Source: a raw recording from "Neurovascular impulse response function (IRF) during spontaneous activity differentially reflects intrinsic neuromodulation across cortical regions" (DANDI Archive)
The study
The authors use widefield imaging of dorsal cortex in awake, head-fixed mice to ask whether the coupling between spontaneous neuronal activity and haemodynamics depends on neuromodulators such as norepinephrine and acetylcholine. Pupil, whisking and body movement track arousal.

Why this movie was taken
It is one of many resting-state recordings, not chosen for what it shows; no stimulus is given. Male Thy1-jRGECO1a mouse Thy1_280, windows over both hemispheres, anterior up. Left: population neuronal calcium (jRGECO1a). Middle: norepinephrine (GRAB-NE). Right: total haemoglobin (blood volume, from reflectance; dilating vessels brighten). All show the same field as change from each pixel's clip median; brighter is more. The clip is 54 s (181 frames, 0.3 s apart) of a 10 Hz recording; calcium uses every 3rd frame, the others every 6th with one interpolated between. Fluorescence was corrected for haemoglobin absorption, but vessel artefacts can remain; images are smoothed and masked, motion and bleaching uncorrected, single cells unresolved, scale not recorded. Separately measured pupil diameter (recording median 29% of eye diameter) is 22-27% until about 28 s, peaks at 43-45% around 38-42 s, then returns to about 30%.

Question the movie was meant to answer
How do calcium, norepinephrine and blood volume vary across the cortex over time, and how do they relate to one another and to arousal?

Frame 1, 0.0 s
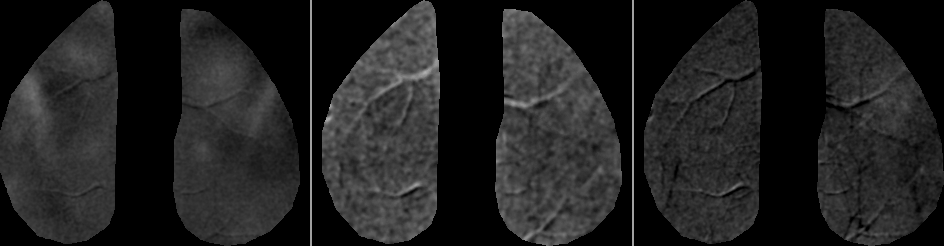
The system is the dorsal cortex of an awake mouse, where neurons, noradrenergic axons and blood vessels share the same tissue. Excitatory neurons expressing jRGECO1a report pooled calcium, largely from spiking and upper-layer processes. Locus coeruleus axons release norepinephrine across wide areas, which GRAB-NE reports. In other work, local activity dilates arterioles within a second or two, raising blood volume, while norepinephrine can constrict vessels and alter neuronal excitability. The recording asks how far this neurovascular coupling shifts as arousal changes without a stimulus.

At the start the mouse is in a low-arousal state, with the pupil at 22-27% of eye diameter, below its median. Neurons are modestly active in patches: an anterolateral strip, probably in somatosensory cortex, and a frontal patch are raised in roughly mirrored places on both sides, as expected if callosal or shared thalamic input links homotopic areas. Norepinephrine is nearly uniform across the cortex, consistent with diffuse release and no regional surge. Blood volume is also fairly even, with only a faint rise anterolaterally in the right hemisphere, near the active strip; one frame cannot show that neurons drove it. The sharp lines along large vessels probably reflect slight motion or imperfect haemoglobin correction, so they are not evidence of transmitter release or dilation.

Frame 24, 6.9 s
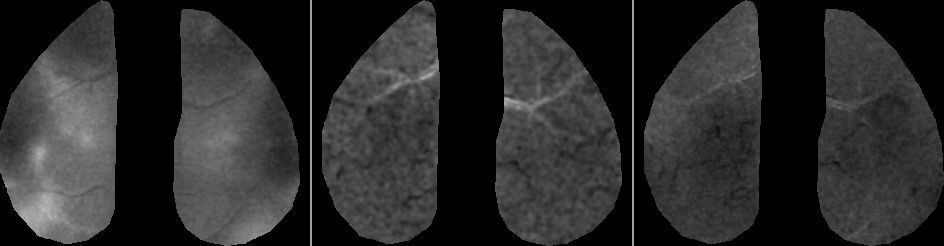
The cortex stays in a low-arousal state, with the pupil still small, while its neurons alternate between brief bilateral activations and weaker, shifting patches. At 0.3 s about half the imaged cortex brightens on both sides for a single frame, and central and medial areas do so more weakly at 3.0-3.3 s. From about 5.1 s neurons in the left lateral cortex, probably somatosensory, brighten, joined by its anterolateral edge at 5.7 s. By 6.9 s they have quietened, and calcium is high across medial and posterior cortex, probably including parietal, retrosplenial and visual areas, more strongly on the left. Linked homotopic networks would give such mirrored activity. This could be a travelling slow wave, separate areas activating in turn, or a response to movement, since the accelerometer also rises between 6 and 8 s after a still period.

GRAB-NE is raised almost evenly over both hemispheres from 1.2 to 3.0 s, then falls by about 1.5% by 4.2 s and stays low. Diffuse norepinephrine release could do this, but a mutant sensor designed not to respond to norepinephrine fluctuates almost as much over seconds in a control mouse, so no single rise can be called a release pulse. The later calcium activation comes without a GRAB-NE rise.

Blood volume rises slightly over both hemispheres at about 1.2 and 3.6 s, each within a second of a bilateral calcium activation, so a weak vascular response may already be following the neurons. It shows no matching posterior rise yet after 6.9 s, as expected with that lag.

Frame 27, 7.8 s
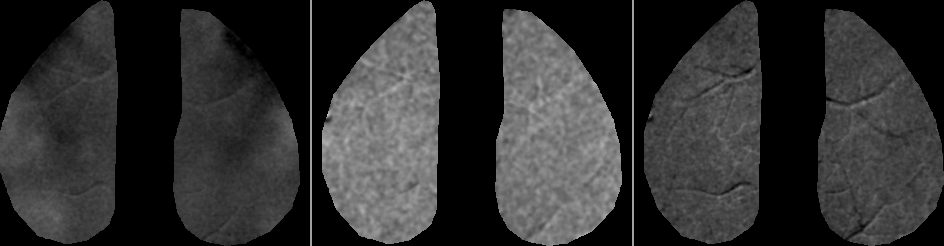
The widespread activation ends abruptly, and many neurons probably fall quiet together. By 7.2 s, calcium has collapsed across the left posterior and medial cortex, dipping lowest near where it had been brightest, while anterolateral patches stay raised on both sides. At 7.5 s lateral patches are raised bilaterally, and by 7.8 s anterolateral calcium has dropped while weak lateral activity persists and left posterior calcium partly recovers. This order resembles the active and silent phases of a slow cortical rhythm, though activity passing between connected areas would look similar.

GRAB-NE rises almost evenly across both hemispheres, by about 1.7%, between the measured frames at 7.2 and 7.8 s, after calcium has fallen and while the pupil remains small. Diffuse norepinephrine release is possible, but it cannot explain the earlier fall, and movement could contribute, since the accelerometer is active here and paired light and dark vessel edges suggest slight shifts.

Blood volume fills in its faint medial deficit by 7.8 s, rising by almost 1 uM where calcium had been highest and hardly at all where it had been lowest. The place and the delay of about a second fit a small neurovascular response, although individual arterioles barely stand out.

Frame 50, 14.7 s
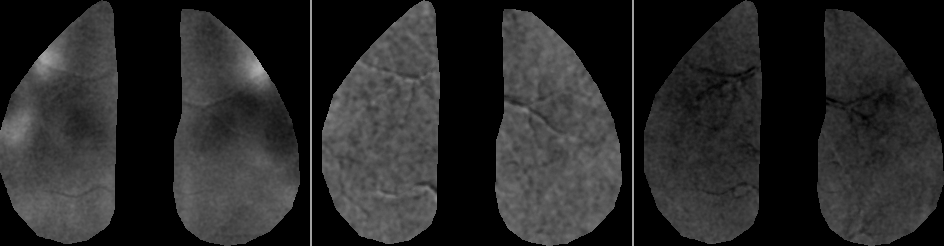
The cortex remains in a low-arousal state, its neurons switching between broad quiet and patchy activity. Calcium dips at 9.0 and 11.4 s, most deeply from left frontal to central cortex and more weakly on the right. It recovers from 9.3 to 10.2 s and, across central and medial areas, at 12.0-12.3 s. By 14.7 s frontolateral neurons brighten almost symmetrically, probably through callosal or shared thalamic drive, while central cortex dims. A small left lateral focus persists from 11.4 to 13.5 s without an equal partner, so local circuits can also act independently.

Blood volume makes small, diffuse rises at about 10.2 and 13 s and falls to a low near 11.4 s, so it follows the two calcium recoveries and the quiet between them within about a second. No arteriole tree lights up and the small foci have no visible vascular counterpart, but the timing suggests that weak neurovascular coupling operates even with a small pupil.

GRAB-NE stays nearly uniform, low at 10.2 s, highest at 12.0 s and low again by 13.2 s. Blood volume does roughly the opposite at 10.2 and 11.4 s. Norepinephrine may be constricting vessels, but residual haemoglobin absorption could give the same relation, and the preceding calcium changes already account for the vascular ones.

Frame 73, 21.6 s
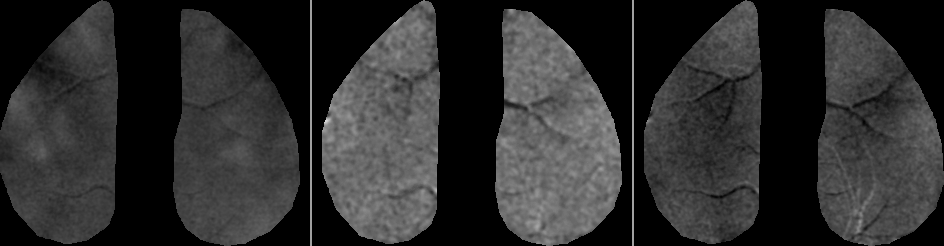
The cortex stays in its low-arousal, small-pupil state, but the two hemispheres now partly uncouple. After the frontolateral foci, left anterolateral neurons, probably somatosensory, flare intensely at 15.3 s with only a weak right lateral partner, and by 15.6-15.9 s activity covers both hemispheres. Neurons then fall quiet, first most deeply in left frontal to central cortex. At 18.0 s nearly the whole left hemisphere is silent while right lateral neurons stay active. A brief bilateral recovery at 18.6 s brings the sides together again, but by 20.4 s the imbalance has reversed, with a left anterolateral band active, and by 21.6 s only weak patches remain. Callosal or shared thalamic drive therefore does not always synchronise the sides; local circuits probably set when each recovers.

Blood volume rises diffusely by about 1 uM at 16.8 and 19.2 s, each within about a second of a bilateral activation, and falls during the quiet between. That fits weak neurovascular coupling at low arousal. Right posterior vessels brighten too, but they reverse contrast at 20.4 s, so movement is likelier there than dilation.

GRAB-NE is lowest near 18.0 s and higher across both hemispheres from 19.2 to 21.6 s, outlasting these calcium changes, with no change in pupil. Tonic norepinephrine may be rising, but sensor background or contamination could drift this much. Its relation to blood volume is inconsistent: both rise at 19.2 s, then part at 20.4 s.

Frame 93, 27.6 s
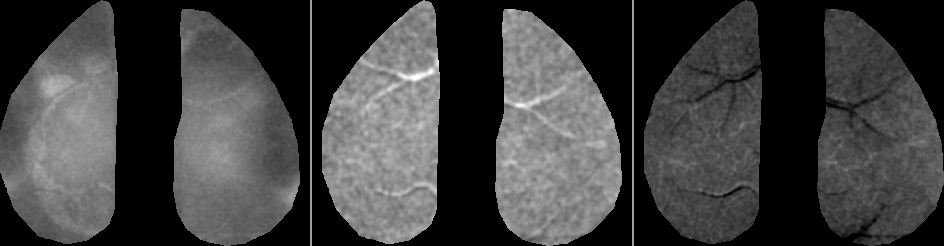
The cortex may be starting to leave its low-arousal state, since neurons join strong bilateral activations just before the pupil begins to dilate at about 28 s. Until 25.5 s they continue the earlier alternation: quiet at 22.5 s, a modest bilateral rise at 23.7-24.0 s, quiet again, then a left lateral band beside a dim centre. At 25.8 s frontal and central cortex falls to its deepest quiet so far on both sides, and within 0.3 s more than half the imaged cortex is active. Discrete foci appear in roughly matching central and lateral areas by 26.7-27.0 s, probably somatosensory; activity drops briefly at 27.3 s and returns at 27.6 s across central and posterior cortex, with a left frontolateral focus, perhaps motor cortex. The accelerometer records one of its larger movements between 26 and 28 s (about 8 mV against a median of 1.8), so movement-related drive is a strong candidate, alongside a slow-rhythm rebound.

Blood volume rises by about 2 uM over both hemispheres from 25.8 to 27.0 s, about a second after the activation at 26.1 s, and partly falls back by 27.6 s. It is diffuse rather than confined to the active foci, as a widespread response or a movement effect would be.

GRAB-NE fluctuates, with a sharp dip at 22.2 s, then rises across both hemispheres by 27.6 s, after calcium. Locus coeruleus axons may be releasing norepinephrine at arousal onset, but the same large vessels brighten here and darken in blood volume, so residual absorption or motion contributes.

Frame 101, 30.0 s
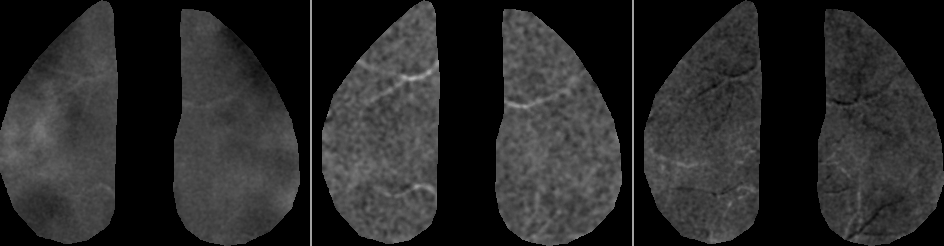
The bilateral activation peaks and then breaks up, and small vessels seem to answer it, giving the clearest local neurovascular coupling so far. At 27.9 s neurons are strongly active across left central and posterior cortex, and more weakly across right medial cortex and its posterolateral edge. By 28.5 s only a narrow left posterolateral band and scattered foci persist. Activity partly rebounds at 28.8 s, then subsides; by 30.0 s most cortex is quiet except a weak left anterolateral patch.

Fine branching vessels, probably pial arterioles, brighten in blood volume over central and posterior cortex on both sides by 28.8 s, about a second after the calcium peak, and largely fade by 30.0 s. That place and delay fit dilation driven by local activity, though movement could contribute.

GRAB-NE falls across both hemispheres by 30.0 s as pupil dilation begins, so the 27.6 s rise did not start a sustained norepinephrine increase. Its earlier dip in left posterior cortex, beside the brightened vessels, may reflect residual haemoglobin absorption.

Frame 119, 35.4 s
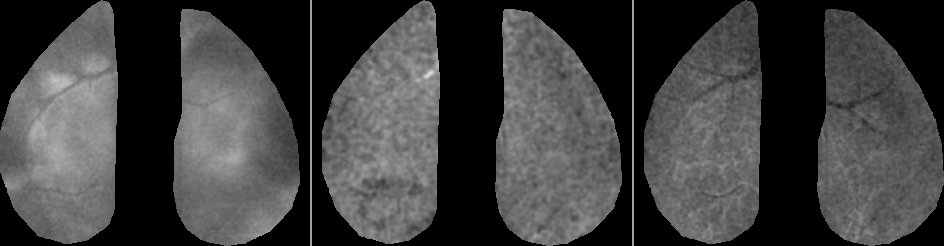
The pupil holds a small plateau near 30% of eye diameter while neurons alternate between quiet and broad bilateral activation, ending in an activation that covers most of the cortex. After weak left lateral patches at 30.9-31.8 s, medial and central neurons light up on both sides for one frame at 32.1 s and fade by 32.7 s. At 33.6 s left frontal to central neurons fall especially low while a lateral focus persists. From 34.5 s medial and posterior neurons are active on both sides, and by 35.4 s over four-fifths of the imaged cortex is raised, including strong left frontal foci, perhaps motor cortex. Accelerometer and whisking readings climb across this interval, so movement-related drive is likely, though a slow-rhythm rebound is also possible.

GRAB-NE is high across both hemispheres around 31.2 s, lower by 31.8 s and lowest at 34.2 s; it has regained about 1.5% by 35.4 s, after calcium rose. It shows no lasting climb yet, but neither does the pupil.

Blood volume falls in matching central areas by 31.8 s, after the neuronal quiet, and recovers modestly by 33.0-33.6 s after the activation at 32.1 s. It drops again, then rises by more than 2 uM from 34.2 to 35.4 s, with fine vessels brightening centrally and posteriorly about a second after calcium rises, supporting local coupling. Left posterior GRAB-NE dips there, so absorption may contaminate it.

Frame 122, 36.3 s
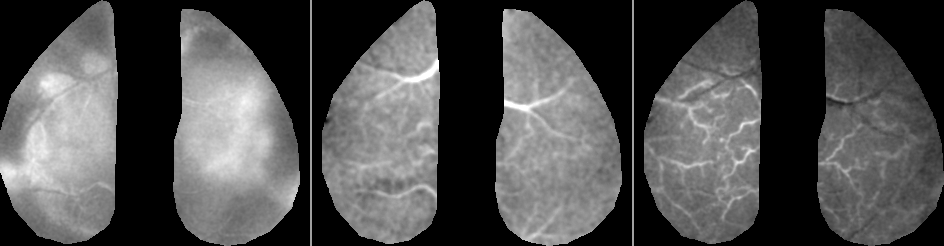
The cortex is moving into an arousal surge: its neurons join a strong bilateral activation and pial arterioles dilate ahead of the pupil peak. Calcium eases slightly at 35.7 s, then two right lateral foci, probably somatosensory and perhaps barrel cortex, ignite at 36.0 s and by 36.3 s give way to a broad central-lateral crescent. Left lateral and frontolateral neurons are also strongly active, and nearly all the imaged cortex is above its median. Whisking reaches its highest level of the clip so far between 34 and 36 s and body movement is also raised, so movement-related drive probably contributes.

Branching vessels brighten in blood volume by 36.0 s, and the tissue between them fills as well, about twice as much on the left, where calcium was stronger at 34.8-35.4 s. Their continuous trees favour real dilation, probably answering that earlier activity; the newer right foci are too recent to have caused it.

GRAB-NE rises across both hemispheres by 36.3 s, after calcium and dilation begin. Locus coeruleus axons are probably releasing norepinephrine as arousal climbs, but bright large vessels, some dark in blood volume, show that absorption or motion artefact contributes.

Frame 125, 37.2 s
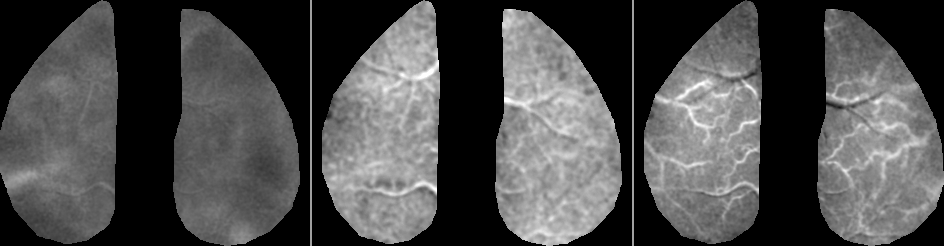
The neurons end their strong activation within about 0.6 s, while blood volume is still rising and GRAB-NE has climbed well above its low-arousal level. Right lateral calcium first sharpens into a narrow crescent at 36.6 s, dims by 36.9 s and is gone by 37.2 s, leaving a lateral area only at its median; on the left a posterolateral band stays bright. So rising arousal has not yet replaced abrupt active-to-quiet switching with steady activity.

Right-hemisphere arterioles brighten in blood volume between measured frames at 36.6 and 37.2 s, including lateral branches near the foci that ignited at 36.0 s, and the tissue between them fills by nearly 2 uM. This catch-up about a second later supports local neurovascular coupling, while left arterioles stay dilated. Large trunks joining the midline are instead darker than the tissue around them, as draining veins are at movement onset in other mice (PMC11931294), though motion could add to this.

GRAB-NE rises over both hemispheres by 36.6 s, while calcium is still high, and has only begun to ease at 37.2 s as calcium falls. It includes frontal cortex, where blood volume has changed little. Locus coeruleus release is plausible, since noradrenergic axons are known to be active ahead of rapid pupil dilation (PMC5105162), but overcorrection or motion could contribute.

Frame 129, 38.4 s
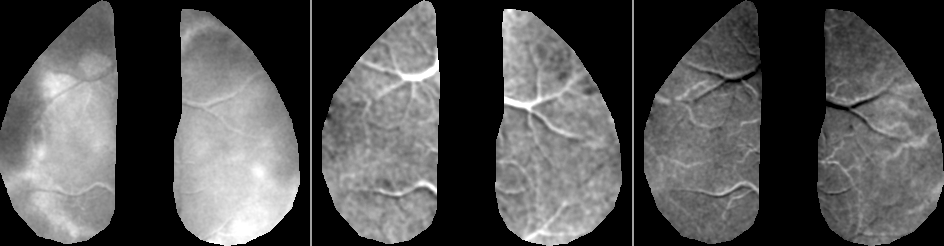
As the pupil nears its peak, the cortex re-enters broad activity within 0.3 s of falling quiet, so high arousal brings quick reactivation rather than long silence. At 37.5 s neurons brighten across central and medial cortex on both sides, with left posterolateral and frontal foci. Activity then spreads unevenly: separate right central and lateral foci appear at 37.8 s, and by 38.4 s right posterior cortex, probably visual, is strongest beside a sharp lateral focus. Neurons at the far left lateral edge barely take part, staying close to their median, perhaps through local inhibition. Movement or arousal-related thalamic drive could produce this.

Arterioles fade, first on the left by 37.8 s, then on the right by 38.4 s, and frontal blood volume falls. This fits recovery after the quiet at 37.2 s, though norepinephrine-driven constriction is possible; the new activity has no clear dilation yet. Midline-joining trunks stay darker than the tissue around them, as draining veins would if they lose blood early in movement.

GRAB-NE dips by 37.8 s, more on the left, and partly recovers by 38.4 s, but never returns to its level before the surge. The climb is therefore uneven but sustained so far, as expected if locus coeruleus output rises with the pupil. Large vessels bright here but dark in blood volume suggest artefact on top.

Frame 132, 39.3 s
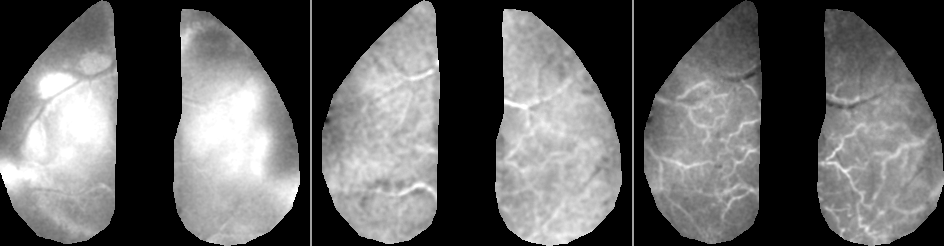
At peak pupil dilation, neurons move from scattered foci into intense bilateral activation, and pial arterioles appear to follow the preceding activity. Right posterior calcium fades by 38.7 s as paired lateral foci strengthen, probably in somatosensory cortex. A left anterolateral strip and frontolateral focus flare at 39.0 s, and central activity, already high on both sides, reaches its strongest level so far by 39.3 s. A right far-lateral band stays lower than its surroundings, so even high arousal does not recruit all areas equally. The accelerometer's largest reading so far falls between 38 and 40 s, so movement probably drives part of this, as could arousal-related thalamic input.

Branching arterioles brighten centrally and posteriorly, including right posterior cortex, where calcium was high at 38.4 s; central cortex had also been active then. This supports local coupling with a delay of about a second. The 39.3 s blood-volume frame is interpolated, so exact onset is uncertain.

GRAB-NE rises across both hemispheres to its highest level so far by 39.0 s, including frontal cortex, where blood volume is still near its median, while large-vessel contrast weakens. Diffuse locus coeruleus release is therefore plausible, though absorption or motion could still contribute.

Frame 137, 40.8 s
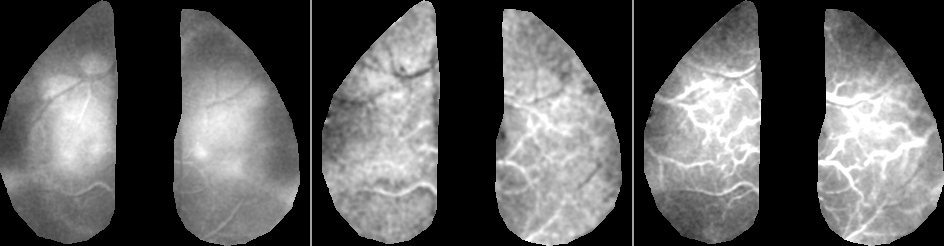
With the pupil at its peak, central neurons hold their activation for more than a second instead of falling silent, the vessels answer with the strongest dilation so far, and GRAB-NE reaches its highest level. Calcium stays high centrally in both hemispheres, eases at 40.2 s, rebounds at 40.5 s and drops by 40.8 s, while lateral and posterior neurons are less active.

Arterioles brighten and their bright profiles broaden progressively through 40.8 s, and the central tissue between them fills too, probably as blood enters smaller vessels. Posterior-pole tissue dims slightly and frontal blood volume stays comparatively low, so the rise follows the active territory. It continues as calcium falls, as expected when vessels integrate about a second of past activity.

GRAB-NE stays about 2-3% above its median across both hemispheres, peaks at 40.2 s and eases by 40.8 s, so its slow climb runs alongside the pupil. It rises most where blood volume rises most and shows bright arterioles, suggesting haemoglobin overcorrection, but it is also up by over 2% in frontal cortex, where blood volume rises much less. Diffuse norepinephrine release fits that component. It is not proof: in a control mouse the mutant sensor, which should not detect norepinephrine, also rose by about 2% as the pupil dilated, and sharpened vessel edges at 39.6 s suggest brain motion.

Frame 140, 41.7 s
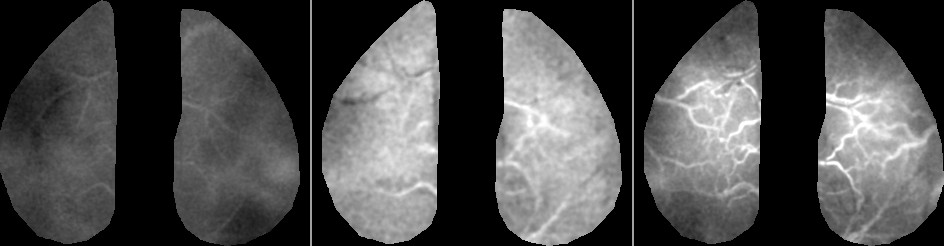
The sustained central activation ends in a broad silence while the pupil is still near its peak, and the arterioles outlast it before starting to recover. Calcium falls steeply on both sides by 41.1 s, lingers in left central cortex to 41.4 s, and by 41.7 s is lowest in left anterolateral and right posterior cortex; a weak right lateral patch recovers. High arousal therefore prolonged one active phase without abolishing the switch to quiet, perhaps through adaptation, inhibition or the end of a movement.

Arterioles stay dilated through 41.4 s, then seem to narrow on both sides by 41.7 s, about a second after calcium fell. That fits vessels relaxing back as neuronal drive ends, though the last blood-volume frame is interpolated.

GRAB-NE remains near its peak level, gaining about half a percent by 41.4 s even as calcium falls, so like blood volume it outlasts the neuronal activity. Continuing locus coeruleus release while the pupil is wide could explain this and might help constrict vessels, but its bright arterioles still suggest haemoglobin overcorrection.

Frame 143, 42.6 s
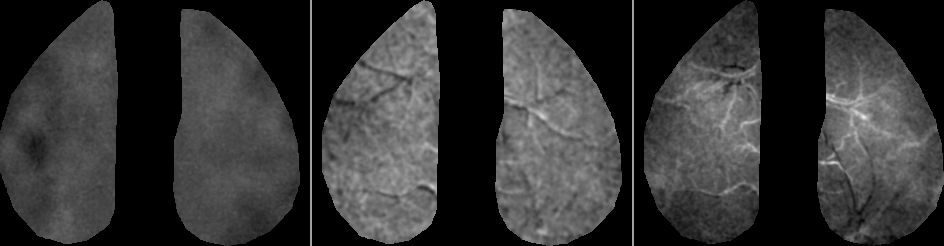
The neurons stay mostly quiet as the pupil begins to come off its peak, and the arterioles, losing their drive, return toward resting calibre. Calcium makes only a weak, brief recovery in left central cortex, with a small right medial focus, at 42.0 s. It then evens out: the right posterior low fills by 42.6 s and the left anterolateral one shrinks to a small lateral pit, so local circuits leave the silent phase at different times.

Arterioles fade progressively on both sides, and the tissue between them dims too, as expected when smooth muscle regains tone one to two seconds after activity ended. A right posterior vessel darkens below its median, perhaps through constriction, but its paired edges suggest slight motion.

GRAB-NE falls across both hemispheres alongside blood volume, and its bright arteriole pattern weakens. Norepinephrine clearance as arousal wanes is possible, but this shared decline strengthens the case that haemoglobin overcorrection inflated the 41.4 s rise.

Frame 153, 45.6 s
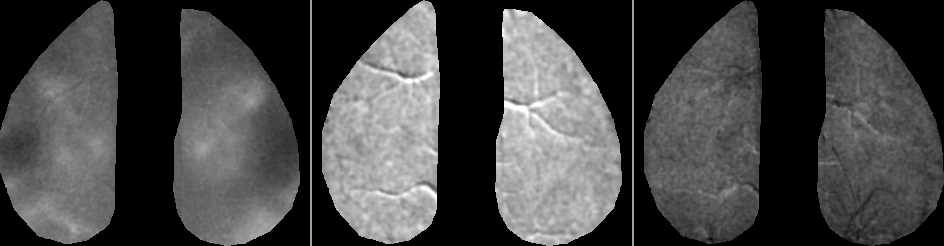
As the arousal surge wanes, neurons sink into about two seconds of central quiet, then switch back on together across both hemispheres. Central calcium falls on both sides by 43.5 s and stays low through 45.0 s, but the edges wake separately: right frontal neurons, probably motor cortex, brighten at 44.1 s, and a left anterolateral rim at 44.7 s. By 45.6 s central, frontolateral and posterior-edge neurons are active in roughly mirrored places, while lateral cortex stays low. The mouse is almost still from 42 to 44 s and moves again between 44 and 46 s, so movement-related drive is a good candidate for this reactivation, with callosal or shared thalamic links synchronising it.

Arterioles finish fading by about 43.8 s, completing recovery during the long quiet. Blood volume then levels off, about 0.5-1.2 uM above its median with a small rise at 45.0 s, rather than falling further. The new activity is too recent for dilation.

GRAB-NE climbs by about 1.7% across both hemispheres from 42.6 to 45.6 s, although the pupil is returning from its peak. Locus coeruleus axons may fire with the renewed movement, but sensor background would look similar, and the abrupt switch of large vessels from dark to sharply edged suggests brain motion.

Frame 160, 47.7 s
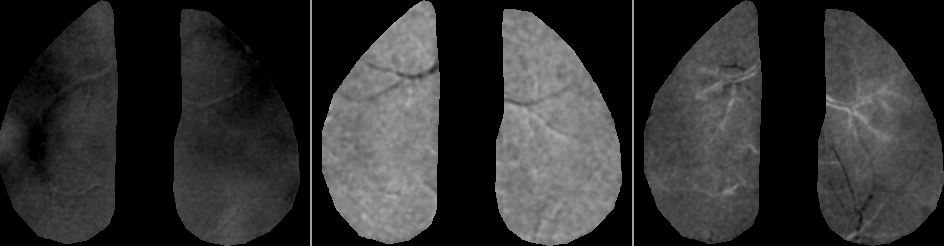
As the pupil settles back toward its median, the neurons end their shared activation in under a second, and blood volume rises in answer to it. Calcium contracts from frontolateral and central areas into matching central foci by 46.2 s, stronger on the right, and these are gone by 46.8 s. Lateral neurons, low until then, now take weak turns: first on the left, then on the right at 47.4 s. By 47.7 s most cortex is deeply quiet, lowest in left anterolateral and right frontolateral areas. Spread between neighbouring areas could explain this order, as could separate activation.

Right frontal-central tissue fills and fine posterior vessels brighten by 46.8 s, about a second after nearby neurons were active. This supports local coupling persisting after the arousal peak, and the rise again outlasts calcium. The large branching trunks that brighten on both sides by 46.2 s join the midline and had been darker than the tissue around them during the main dilation, so they are probably draining veins refilling, or shifting slightly, rather than arterioles dilating.

GRAB-NE falls across both hemispheres by 46.2 s as blood volume rises. Waning norepinephrine could permit dilation, but residual absorption would look the same, and reversing large-vessel contrast suggests motion.

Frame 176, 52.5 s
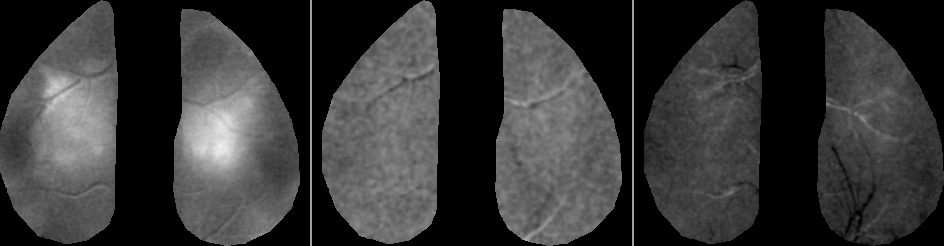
With the pupil back near its median, neurons stay mostly quiet for about four seconds, then switch into a strong bilateral activation. Until 51.6 s only weak local groups brighten: left anterolateral and right lateral neurons at 49.2 s, a right frontolateral edge with small paired central foci at 50.1 s, and a narrow right lateral band at 51.6 s. Frontolateral cortex dips on both sides at 51.0 s. By 52.5 s central neurons are highly active in mirrored places, probably somatosensory, more strongly on the right. Such surges therefore do not need peak arousal. Movement could drive this one, since the accelerometer reads about 11 mV from 52 s, its highest of the clip; yet it read 6-7 mV from 48 to 52 s while the cortex stayed mostly quiet, so movement alone does not guarantee a cortex-wide response.

Blood volume declines overall through 51.6 s, consistent with low drive. The interpolated blood-volume frame at 52.5 s shows no clear dilation, as expected if vessels lag activity by about a second.

GRAB-NE fluctuates across both hemispheres, falling by 48.6 s, recovering by 50.1 s and falling again by 51.0 s, without leading the surge or consistently opposing blood volume. Reversing large-vessel contrast suggests motion contributes.

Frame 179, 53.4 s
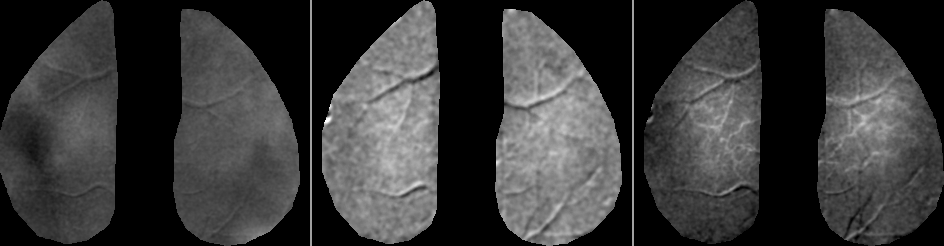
The neurons end the bilateral surge in under a second, and pial arterioles dilate over the same territory as they fall quiet, repeating the peak-arousal sequence with the pupil near its median. By 52.8 s right central calcium dims while activity extends into anterolateral cortex, and on the left a narrow anterolateral strip outlasts the central decline. This could be spread between neighbouring somatosensory and motor areas, or separate activation. By 53.4 s most cortex is quiet and left lateral neurons are especially low.

Branching arterioles and the tissue between them brighten centrally on both sides between measured frames at 52.8 and 53.4 s, about a second after central calcium was high. This supports local neurovascular coupling without peak arousal.

GRAB-NE is low at 52.8 s and higher across both hemispheres by 53.4 s, after the surge. Its central emphasis and bright arterioles match blood volume, suggesting haemoglobin overcorrection, and sharpened large-vessel edges suggest motion. It also rises in frontal cortex, where blood volume changes less, so some diffuse norepinephrine release remains possible.

